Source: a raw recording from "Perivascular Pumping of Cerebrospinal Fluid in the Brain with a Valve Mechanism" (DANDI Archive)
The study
The authors image penetrating branches of the middle cerebral artery in living mice by two-photon microscopy, at 0 and 100 µm depth, with whisker air puffs used to study functional hyperemia (the blood-flow response to neural activity). They ask how arterial wall motion could pump cerebrospinal fluid along the spaces around these vessels.

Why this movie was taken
It is one of many recordings collected to follow these arteries before, during and after whisker stimulation; it was not picked for what it shows and may be uneventful. The mouse is a male C57BL/6JRj, 80 days old, imaged at 0 µm, the upper plane. FITC dye in the blood makes vessel lumens bright, so lumen width reports diameter; the wall and surrounding fluid are not labelled. One grayscale panel: the round profile near the centre is the penetrating artery in cross-section; the other vessels are not identified. Baseline 0 to 30 s, air puffs 30 to 60 s (protocol timing), no stimulus 60 to 89 s. Each of 178 frames averages 57 raw frames (about 0.5 s), so heartbeat pulsation is not resolved. Contrast is fixed; motion and bleaching are uncorrected. Comb-like edges are a scan artefact. Scale not recorded; the view may be rotated or mirrored.

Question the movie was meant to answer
Does the artery's lumen diameter, shape or position change over the recording, and if so, how does this relate to the stimulus period?

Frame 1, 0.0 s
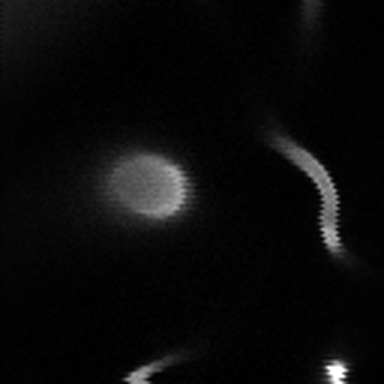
A penetrating branch of the middle cerebral artery is carrying blood from the brain surface down into cortex, and at rest it is open and nearly round, cut across as a plasma-filled disc. FITC marks only the plasma. Red cells exclude the dye, so the paler core and brighter crescent along one side may reflect an uneven red-cell stream beside a plasma-rich layer, though a tilted vessel could look similar. The soft halo on the opposite flank fits an oblique course or out-of-focus lumen. A slender neighbouring vessel curves past and fades at both ends as it leaves the focal plane; its identity is unknown.

Around the lumen, in the dark, lie endothelium, a ring of smooth muscle and the perivascular space holding cerebrospinal fluid. From other work, smooth-muscle tone sets the diameter: it drifts in slow spontaneous vasomotion, and active neurons, with astrocytes and endothelium, relax it to raise local flow. Because the outer tissue boundary is compliant but confined, a widening artery should displace the fluid beside it.

Whisker puffs from 30 s will test that relaxation. This frame is unstimulated baseline, so it supplies the reference for width, shape and position; a single frame cannot show whether tone is steady.

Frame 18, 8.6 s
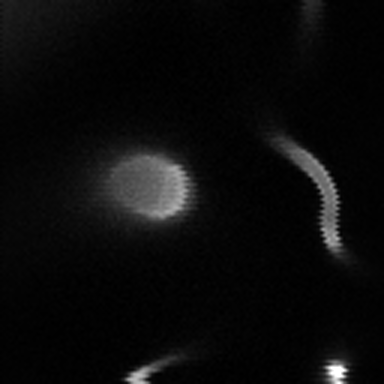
Smooth muscle is letting the artery widen very slowly at rest: through these first 8.6 s of unstimulated baseline the lumen gains about 3% in diameter, a creep several times larger than frame-to-frame flicker, while its outline stays rounded. Constriction and relaxation are therefore close to balanced but not exactly so. The creep could be one limb of slow vasomotion, whose cycles in other work often last around ten seconds or more, or a vessel still settling after the recording began; this stretch is too short to tell. The neighbouring vessel keeps its course and calibre, so a sideways tissue shift does not explain it. A wall moving this slowly is probably displacing little perivascular fluid; heartbeat pulsation is averaged away and could still be moving it.

The FITC-rich crescent stays on the same flank and looks slightly broader and more sharply set off from the core now. Its persistence points to a lasting feature, either a stable plasma-rich stream or the vessel's tilt, rather than a passing cluster of red cells.

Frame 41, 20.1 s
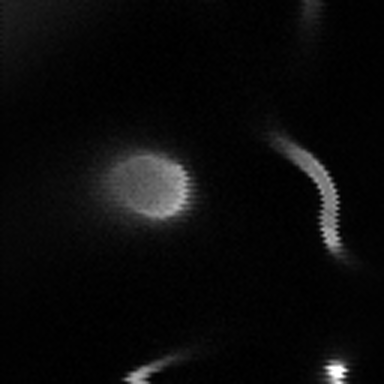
Smooth muscle is now holding the artery at a steady resting tone: from 8.6 to 20.1 s the lumen adds only about 1% in width and the slow early widening levels off after about 12 s, with a near-round outline and an unchanged neighbouring vessel. That span would fit about one cycle of the roughly 0.1 Hz vasomotion known from other work, yet no regular oscillation shows, so any present must be well under 1% of diameter. Slow wall motion is therefore likely displacing little perivascular fluid, and the stretch from about 12 s onward is the better pre-stimulus reference.

Inside the lumen, the FITC-rich crescent stays on the same flank but now grades into the core, so its sharper border at 8.6 s was not lasting. The fixed side fits a steady influence such as vessel tilt or a skewed flow stream, while the changing border could reflect shifting red-cell packing. A slight focal shift could also soften it, as the opposite flank looks a little more diffuse too.

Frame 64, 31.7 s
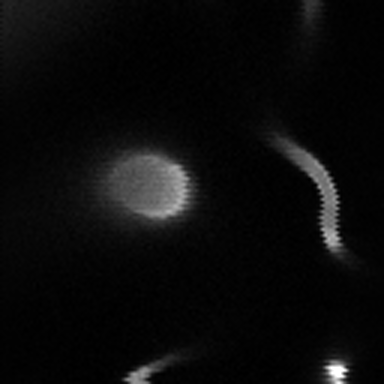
The artery enters the whisker-puff period still at resting tone. About 1.7 s after the protocol's stimulus onset, its lumen has the same width, rounded outline and spacing from the neighbouring vessel as through the last ten seconds of baseline, with no step at the transition. In other work on awake mice, arterioles begin dilating within about a second of whisker stimulation and widen over the next few seconds, so a large, fast response would probably be starting to show. Its absence could mean that smooth muscle has only begun to relax, by an amount too small to see by eye, that the response is slowed (for instance by anaesthesia), or that this branch supplies cortex outside the activated whisker area. The frames cannot yet separate these.

The unchanged spacing and calibre of the neighbouring vessel also argue against a visible tissue shift at puff onset. With the wall still, little extra perivascular fluid is probably being displaced so far.

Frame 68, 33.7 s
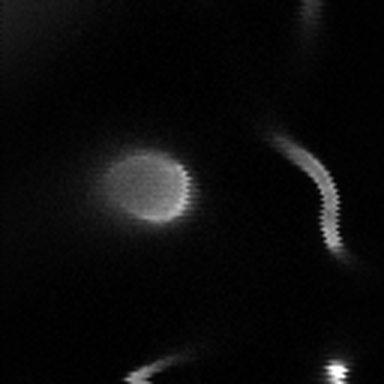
The artery has begun to dilate, most likely because its smooth muscle is relaxing: by 33.7 s the lumen is visibly wider, by roughly 5–10% by eye, and still rounded. Most of the growth comes in the last second, about 3 s into the puff period. The neighbouring vessel keeps its calibre and course, so a sideways tissue shift is an unlikely explanation, and a focus change is less likely.

The timing fits functional hyperemia, in which active neurons and their partner cells lower smooth-muscle calcium and blood pressure pushes the slackened wall outward. This favours a delayed response over the earlier suggestion that the branch lies outside the activated area. A spontaneous vasomotion upswing remains possible, though baseline showed none this clear.

The wall moves unevenly, more on the flanks facing away from the neighbour than toward it, perhaps through tilt or uneven surroundings. The expanding wall should be starting to displace perivascular fluid, which is unlabelled here.

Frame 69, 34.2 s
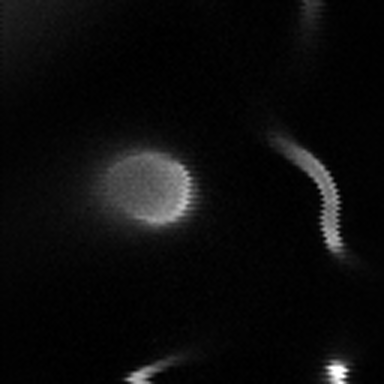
The artery is still dilating fast: this half-second alone adds about 3-5% to lumen diameter, roughly ten times the baseline flicker, bringing the gain to about 13% over resting width. Smooth muscle is therefore still in its steep relaxing phase, about 4 s into the puff period, with no sign of recoil. The speed, close to 10% of diameter per second at its height, has no counterpart in the thirty seconds of baseline, which makes a chance vasomotion upswing less likely, though it cannot be excluded in one trial.

Every flank now moves outward, the wall facing the neighbouring vessel included, but the lower flank moves two to three times as far as the upper one. The neighbour keeps its calibre and is itself displaced slightly away from the artery, by roughly a quarter of the movement of the wall that faces it. That is what soft tissue should do when an expanding artery pushes on it through the perivascular space, although a small shift of the whole field could look similar.

The crescent looks broader, perhaps from a changed red-cell stream. With the wall moving this fast, displacement of perivascular fluid should be near its greatest, though the fluid is not visible here.

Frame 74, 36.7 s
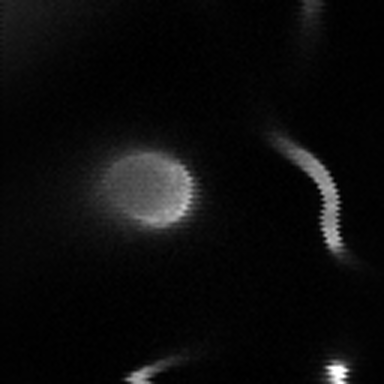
The artery has nearly stopped widening: over these 2.5 s the lumen gains only another 1-2%, almost all of it in the first half-second, and then rides near 15% above resting width with a rounded outline. Smooth muscle has probably reached a new balance in which the partly relaxed, stretched wall again carries the blood pressure. The abrupt stop after a rise lasting about two seconds resembles the early peak that other work finds within 5 s of whisker air puffs in awake mice (PMC9780254). Nearly 7 s into the puffs there is no recoil, which supports functional hyperemia, although a slow vasomotion upswing could still look like this.

The small remaining gain is along the lower, crescent-bearing flank, while the upper wall holds or draws in slightly. The neighbouring vessel stays in its slightly displaced place at unchanged calibre, so the tissue between it and the artery is still being held outward.

The FITC-rich crescent is broader and less sharply bright, perhaps because wider flow redistributes red cells or the tilted wall has moved. With expansion almost finished, displacement of perivascular fluid should have slowed sharply; the fluid remains unseen.

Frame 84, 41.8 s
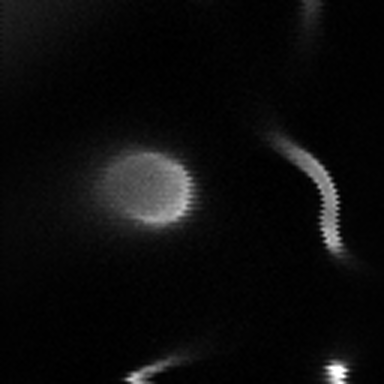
The artery has passed its first peak and begun to regain tone while the puffs continue. The lumen creeps up to about 16% over resting width at 39-40 s, then narrows, and by 41.8 s it is back near 13%. Smooth muscle is therefore contracting again about 11 s into the puff period, with no change of stimulus in the protocol to prompt it. In other work with 30 s whisker stimulation, neuronal calcium peaks at onset and then declines (PMC9780254), so a weakening vasodilator drive could explain the turn; a myogenic reaction of the stretched wall, or a vasomotion swing riding on the response, would look the same.

The neighbour-facing and lower walls draw inward while the upper wall holds. The neighbouring vessel drifts back toward the artery in step, by roughly half the movement of the wall facing it. Because lumen width falls as well, this is not merely a tissue shift: the tissue seems to be relaxing back as the artery stops pushing on it.

Perivascular fluid should now be starting to return beside the narrowing artery, more slowly than it was pushed away.

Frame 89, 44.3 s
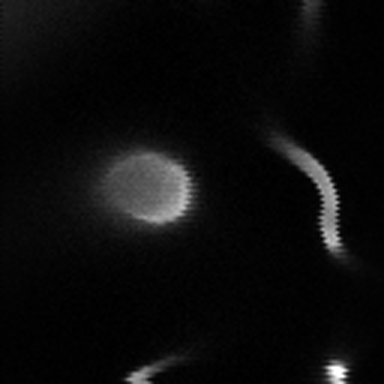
The artery is narrowing during the puffs: from 41.8 to 44.3 s the lumen loses about 3-4% of its diameter, leaving it about 9% above resting width. Smooth muscle is therefore steadily regaining tone more than 14 s into the stimulus, instead of resting at a lowered level. This weakens the idea that neural input simply holds the vessel open; adaptation of the neural drive, a myogenic counter-response or the falling limb of a vasomotion cycle would each produce a sag like this.

The lower flank and the diffuse far flank draw in most, the upper wall least, so the flanks that moved furthest outward are the ones returning. The lower flank looks flatter and more crisply edged as it retreats, which fits real inward movement better than a focal change. The neighbouring vessel keeps its calibre and slips further back toward the artery, as tissue should when the push from the artery eases.

Slow return of perivascular fluid beside the wall is likely in progress, though it is unlabelled here.

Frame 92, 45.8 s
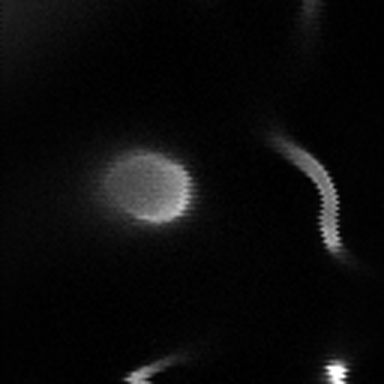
The artery is still narrowing, but more slowly: from 44.3 to 45.8 s the lumen loses about another 1% and sits near 8% above resting width, almost 16 s into the puff period. Smooth muscle has therefore given up about half of its peak relaxation without any end to the puffs. A tone that sags this far under a continuing stimulus argues for a declining drive or an opposing myogenic response, or for vasomotion superimposed on the dilation; the frames do not separate these.

Most of the small retreat is on the lower far flank, whose flattening persists, while the other walls barely move. The neighbouring vessel is nearly back at its resting place. Its middle stretch looks dimmer than at 44.3 s at unchanged calibre, undoing a brief brightening, which shifting red-cell packing could explain. The FITC-rich crescent also grades more broadly into the core toward the upper flank facing the neighbour. With the wall moving slowly, little perivascular fluid should be returning in this short stretch.

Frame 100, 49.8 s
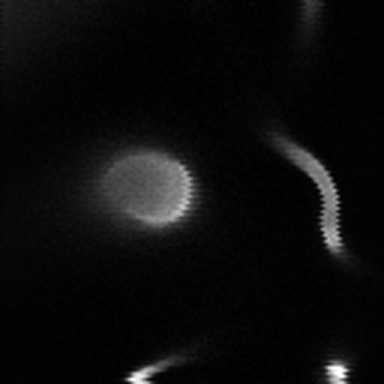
The artery dilates a second time, nearly 20 s into the puff period. Its narrowing bottoms out near 48 s at about 7% above resting width; then smooth muscle relaxes abruptly, and by 49.8 s the lumen has gained about 6-7%, nearly all in the last second. At up to 9% of diameter per second, this matches the speed of the first dilation, so it looks like a fresh vasodilator event rather than continued settling.

All the walls move outward, the lower and far flanks most and the upper wall least, repeating the first pattern. The neighbouring vessel is displaced away from the artery again at unchanged calibre, and returned in between, so tissue displacement follows the artery's width.

What triggered it is not visible. In other work, smooth muscle calcium under 30 s of whisker stimulation falls twice, at about 2.5 s and again between 20 and 30 s, and astrocyte signalling supports the late phase (PMC9780254); this second step is close to that timing but much sharper. A movement or arousal of the mouse, uneven puff delivery or a strong vasomotion swing could also do it. Perivascular fluid should be displaced again about as fast as in the first dilation.

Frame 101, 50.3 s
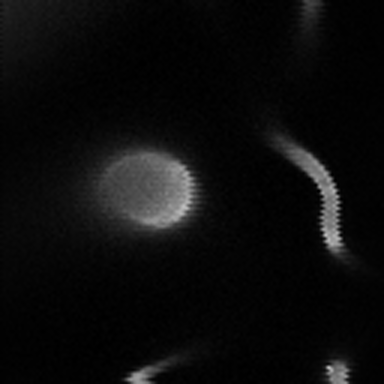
The artery is still dilating steeply about 20 s into the puff period: this half-second adds roughly 3-4% of diameter, about ten times baseline flicker, and takes the lumen to about 18% above resting width, already past its first peak. Smooth muscle is therefore still relaxing in the same rapid second event that began after 48 s. The wall moves outward on every side, most along the lower and far flanks and least above, and the neighbouring vessel is pushed a little further away at unchanged calibre.

The two vessel segments at the lower edge of the view dim within this same half-second, each by a quarter or more, without narrowing. A drop that fast, while the neighbouring vessel keeps its brightness and sharpness, is hard to explain by drifting focus alone. Denser packing of dye-excluding red cells, perhaps from flow redistributed as the artery opened, is a possible cause, but red-cell flow is not measured here. Perivascular fluid should still be moving away from the expanding artery.

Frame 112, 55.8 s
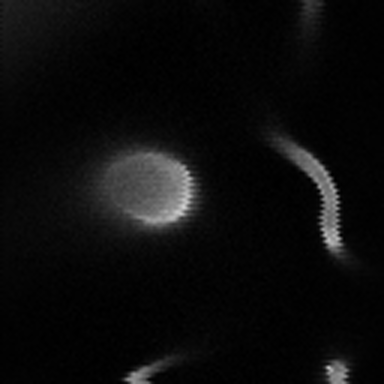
The artery reaches its greatest width and then begins to regain tone while the puffs continue. It peaks at about 50.8 s, when the lumen is roughly 20% wider than at rest, and by 55.8 s it has narrowed to about 15%. Smooth muscle therefore relaxes within two seconds and recontracts over many, a lopsided time course like that of the first dilation. The puffs last until 60 s in the protocol, so their end cannot be the cause of the turn; a fading drive, a myogenic response to the stretched wall or the falling limb of a vasomotion swing remain possible.

The lower wall and the diffuse far wall move inward while the upper wall barely moves, so the flanks that expanded furthest are again those returning. The neighbouring vessel keeps its calibre and slides back toward the artery, as the surrounding tissue should when the push eases.

The FITC-rich crescent is narrower and brighter again, perhaps from changed red-cell flow. Perivascular fluid should be returning beside the wall, more slowly than it was displaced.

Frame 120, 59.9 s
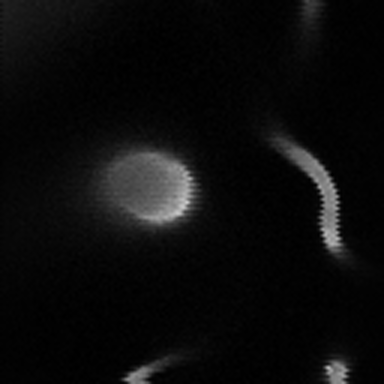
The artery is still narrowing as the puff period ends: from 55.8 to 59.9 s the lumen loses another 3%, falling to about 12% above resting width. Smooth muscle has therefore been regaining tone steadily since about 51 s, at a little under 1% of diameter per second, all of it while the protocol still delivers puffs. A recovery that starts well before the stimulus ends suggests that the vasodilator drive had already passed, or that the stretched muscle was pulling back against it.

The lower and far flanks retreat most, while the neighbour-facing and upper walls barely move. The neighbouring vessel keeps its calibre and eases further back toward its resting place, so the inward movement of the far and lower walls is not a shared sideways shift. The FITC-rich crescent grades more softly into the core, which red-cell redistribution could explain.

Perivascular fluid should be returning slowly beside the wall. This frame gives the end-of-stimulus reference: if the puffs were still holding the vessel open, narrowing should quicken after 60 s.

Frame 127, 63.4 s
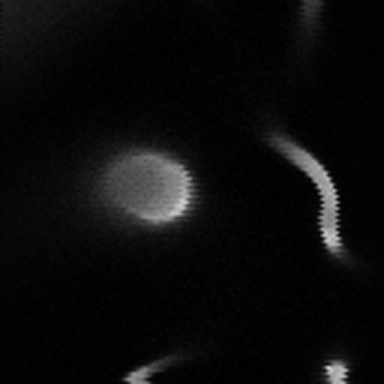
The artery continues to regain tone across the end of the puffs: from 59.9 to 63.4 s the lumen narrows by about 3-4%, to roughly 8% above resting width. The narrowing began about 9 s before the puffs stopped and runs through the protocol's end with no sharp break, so smooth muscle is probably completing a recovery already under way instead of responding to the stop. About half of the second dilation has now been lost. In this pattern vasodilator signals are clearing and smooth-muscle calcium is presumably rising again, though neither is measured here.

The wall draws in on all sides, the neighbour-facing side included, which is what contraction around the whole ring should produce. The neighbouring vessel drifts back in the same direction as the wall facing it, but only about a fifth as far, so tissue movement cannot account for the change.

The neighbour's middle stretch brightens at unchanged calibre in this last half-second, perhaps from looser red-cell packing. Perivascular fluid is probably flowing back slowly as the artery shrinks.

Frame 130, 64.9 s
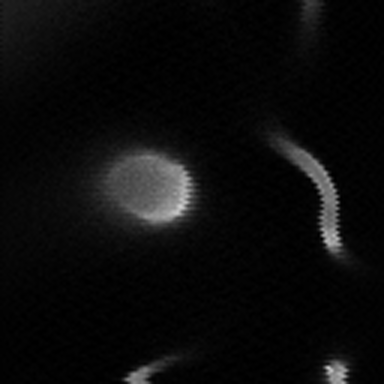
The artery pauses in its recovery, about 7-8% wider than at rest almost 5 s after the puffs end. From 63.4 to 64.9 s the lumen changes by less than 1%, and the walls hold their places within flicker. Smooth muscle has regained well over half of the tone it lost at its widest, and the slower pace than during the puffs suggests that the remaining relaxation is fading gradually. Slow clearance of vasodilator signals would fit, as would a slow drift of tone; this short stretch does not separate them.

The neighbouring vessel stays in place at unchanged calibre. Its middle stretch dims again, undoing the half-second brightening at 63.4 s; denser red-cell packing, which displaces FITC-labelled plasma, could explain such a brief change. With so little net wall motion, little perivascular fluid should be returning during this interval.

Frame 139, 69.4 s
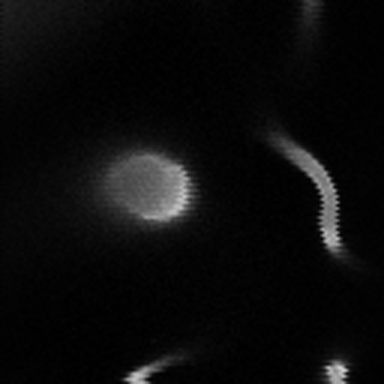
The artery is still regaining tone more than 9 s after the puffs ended: from 64.9 to 69.4 s the lumen narrows by another 2%, to about 5% above resting width. Smooth muscle is recontracting at about half the earlier pace, the slowing expected when a dilation fades toward its resting set point. Vasodilator signals are probably clearing and smooth-muscle calcium rising, though neither is measured. A falling vasomotion limb is a weaker explanation for a decline that has run for about 18 s.

The lower wall and the wall facing the neighbouring vessel draw in most, and the upper wall barely moves, which again returns the flanks that expanded furthest. The neighbour's slight drift is smaller than the movement of these walls, so tissue shift explains only part of it. The FITC-rich crescent is thinner along the lower wall and the opposite flank more diffuse, so a small change in focus could contribute. Return of perivascular fluid beside the wall should be slow.

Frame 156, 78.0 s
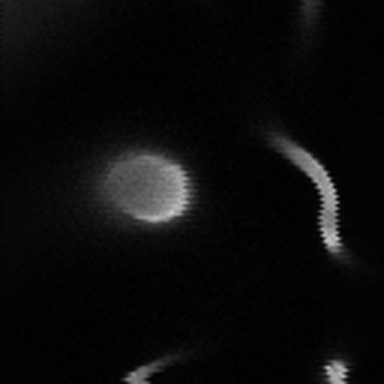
The artery's recovery has levelled off a few percent short of resting width. The lumen narrows to about 4% above baseline by 71 s, holds there until about 76 s, then widens by about 1-2% and stays near 5% at 78.0 s, 18 s after the puffs ended. Smooth muscle has therefore regained most of its tone, and contraction and relaxation are now roughly balanced.

The late widening is uneven: the lower and far walls move out while the upper wall and the wall facing the neighbouring vessel move in, and that vessel keeps its calibre and nearly its place. Part of it is therefore probably a small local displacement or tilt of the artery, with a faint spontaneous rise in diameter possible. Either way it is tiny beside the two stimulus-period dilations. The incomplete return could reflect slowly clearing vasodilator signals or a shift in resting tone.

The FITC-rich crescent reaches farther along the lower wall, consistent with tilt or altered red-cell flow. Little slow movement of perivascular fluid is expected.

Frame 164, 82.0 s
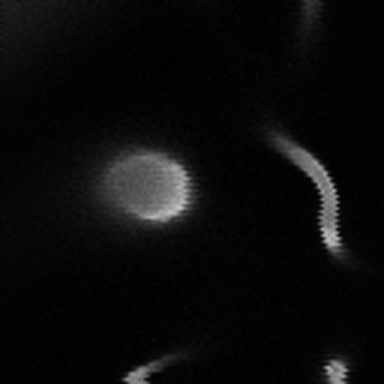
The artery is holding about 5% above resting width 22 s after the puffs ended. From 78.0 to 82.0 s its lumen keeps its width within flicker and stays rounded. The upper wall and the wall facing the neighbouring vessel sit marginally farther out and the lower and far walls slightly farther in, while that vessel keeps its place and calibre. Opposing changes this small suggest the artery has slipped back from its slight displacement at 78.0 s, not that smooth muscle is contracting around the whole ring.

Smooth muscle is therefore balanced at a tone a little below its resting level, having recovered most of what it lost during the puffs. The small residue could be slowly fading vasodilation or a modest drift in tone; resting width itself drifted by a few percent early in the recording, so the two are hard to separate. The neighbour dims along its middle at unchanged calibre, perhaps from denser red-cell packing. Without sustained wall motion, little slow movement of perivascular fluid is expected.

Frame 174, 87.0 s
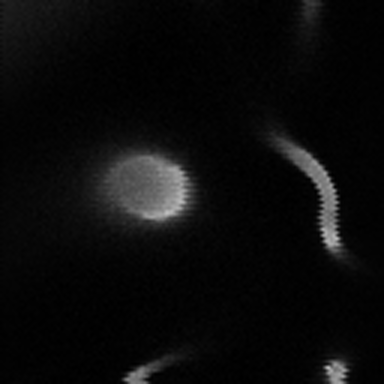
The artery is drawing in again 27 s after the puffs ended: from 82.0 to 87.0 s the lumen narrows by about 3%, mostly after 84 s, to roughly 2% above resting width. Smooth muscle is therefore recovering the last of its resting tone. The wall moves inward on every flank, most along the upper wall toward the neighbouring vessel and least on the diffuse far side, as contraction around the ring should produce. The neighbour keeps its calibre and moves far less than the wall, so sideways tissue shift explains little of this. The FITC-rich crescent is softer, so a slight change in focus or tilt could contribute.

The renewed narrowing after several seconds of steady width suggests either the tail of a slow recovery or a small vasomotion swing added to it. Perivascular fluid returning beside the wall should be slight and slow.

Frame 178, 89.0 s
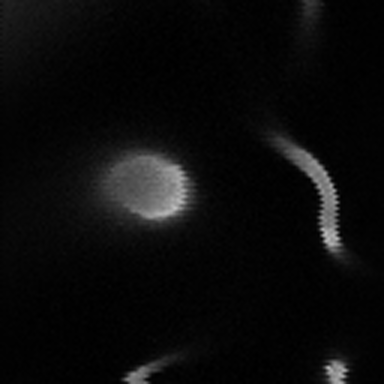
The artery ends the recording almost at its resting width, 29 s after the puffs stopped. From 87.0 to 89.0 s the lumen narrows by about another 1%, to within 1-2% of its baseline average, with the neighbouring vessel unchanged. Smooth muscle has therefore regained nearly all of its resting tone. The inward movement is small on each flank and largest along the lower far side, where the outline looks a little flatter and the FITC-rich crescent softer, so tilt, focus or shifting red-cell flow could contribute to this last step.

Over the whole recording, the artery dilates steeply about 3 s into the puffs, sags, dilates steeply again near 49 s to its greatest width, and then narrows for most of the following 40 s. The first onset fits functional hyperemia; the second has no visible trigger, and the final narrowing begins before the puffs end. Perivascular fluid was probably displaced most rapidly during the two dilations and returned more slowly; the fluid itself was never visible.

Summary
Smooth muscle sets the calibre of this penetrating artery. When the muscle relaxes, blood pressure widens the FITC-filled lumen, and the wall should displace the unlabelled fluid beside it. During baseline the lumen crept up by 3-4% in the first 12 s, then held steady to within about half a percent until 32 s. About 3 s after puff onset the artery dilated steeply, gaining about 13% in diameter by 34.2 s, and reached about 16% at 39-40 s. It then narrowed during the puffs to about 7% at 48 s. A second dilation, as fast as the first, carried it to its greatest width, roughly 20% above baseline at about 51 s (14-20% depending on how the edge is defined). From there it narrowed steadily, to about 12% at 60 s, 8% at 63 s and 4% at 71-76 s, hovered near 5% until about 83 s, and ended within 1-2% of baseline at 89 s. Fluid should have been pushed aside rapidly twice and returned slowly each time.

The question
Diameter clearly changes. The first dilation follows puff onset by about 3 s and fits functional hyperemia; other recordings from this experiment support it, since four out of four checked (two from this mouse at the deeper plane, two from other mice) also dilate steeply near 33-35 s, though one of them had begun to widen just before the puffs. Within the puff period the relation is looser: the artery sags and dilates again near 49 s with no recorded change of stimulus. The last narrowing starts about 9 s before the puffs end and passes through 60 s without a sharp break, so the puffs' end is not what started recovery. One trial cannot say whether the second dilation was evoked, spontaneous or driven by the animal's movement or arousal, which were not recorded here. The outline stays rounded, with a slightly flattened lower flank. The artery's centre shifts only slightly, mainly toward its lower flank, during each dilation.

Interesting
1. The neighbouring vessel moves away from the artery each time it dilates and back as it narrows, in step and at unchanged calibre, by about a fifth of the movement of the facing wall. A blurred vessel farther off does not share this motion, so the artery is probably pushing soft tissue outward. Measurements and simulations elsewhere also find that brain tissue yields as soon as an arteriole dilates (PMC7441569). Confidence is moderate; a local shift of the tissue for another reason is not excluded. Labelled tissue and perivascular fluid, imaged together, would test it.

2. The response has two peaks, each rising within about two seconds and falling over eight seconds or more. Other work on 30 s whisker stimulation describes an early peak and a late phase, with astrocytes supporting the late one (PMC9780254). The second rise here is sharper than that, and comparison recordings re-dilate at different times between about 44 and 63 s, or not at all, so a fixed late phase is not a sufficient explanation. Confidence is high for the two peaks and low for the cause. Recording puffs, whisking and body movement on many trials would test it.

3. The wall expands unevenly: the lower flank moves about twice as far as the upper one in both dilations, more than the small tissue shift can explain. The surroundings or the perivascular space may be uneven, or the vessel tilted. Confidence is high for the asymmetry, low for the cause. Z-stacks with labelled fluid would test it.

4. The bright vessel at the lower edge, beyond the neighbour's lower end, dims within half a second at 50.3 s, during the second dilation, and stays mostly dimmer with brief returns, at unchanged width. Such switching fits changing red-cell packing better than slow focal drift. Confidence is low to moderate. Line scans of red-cell flux would test it.

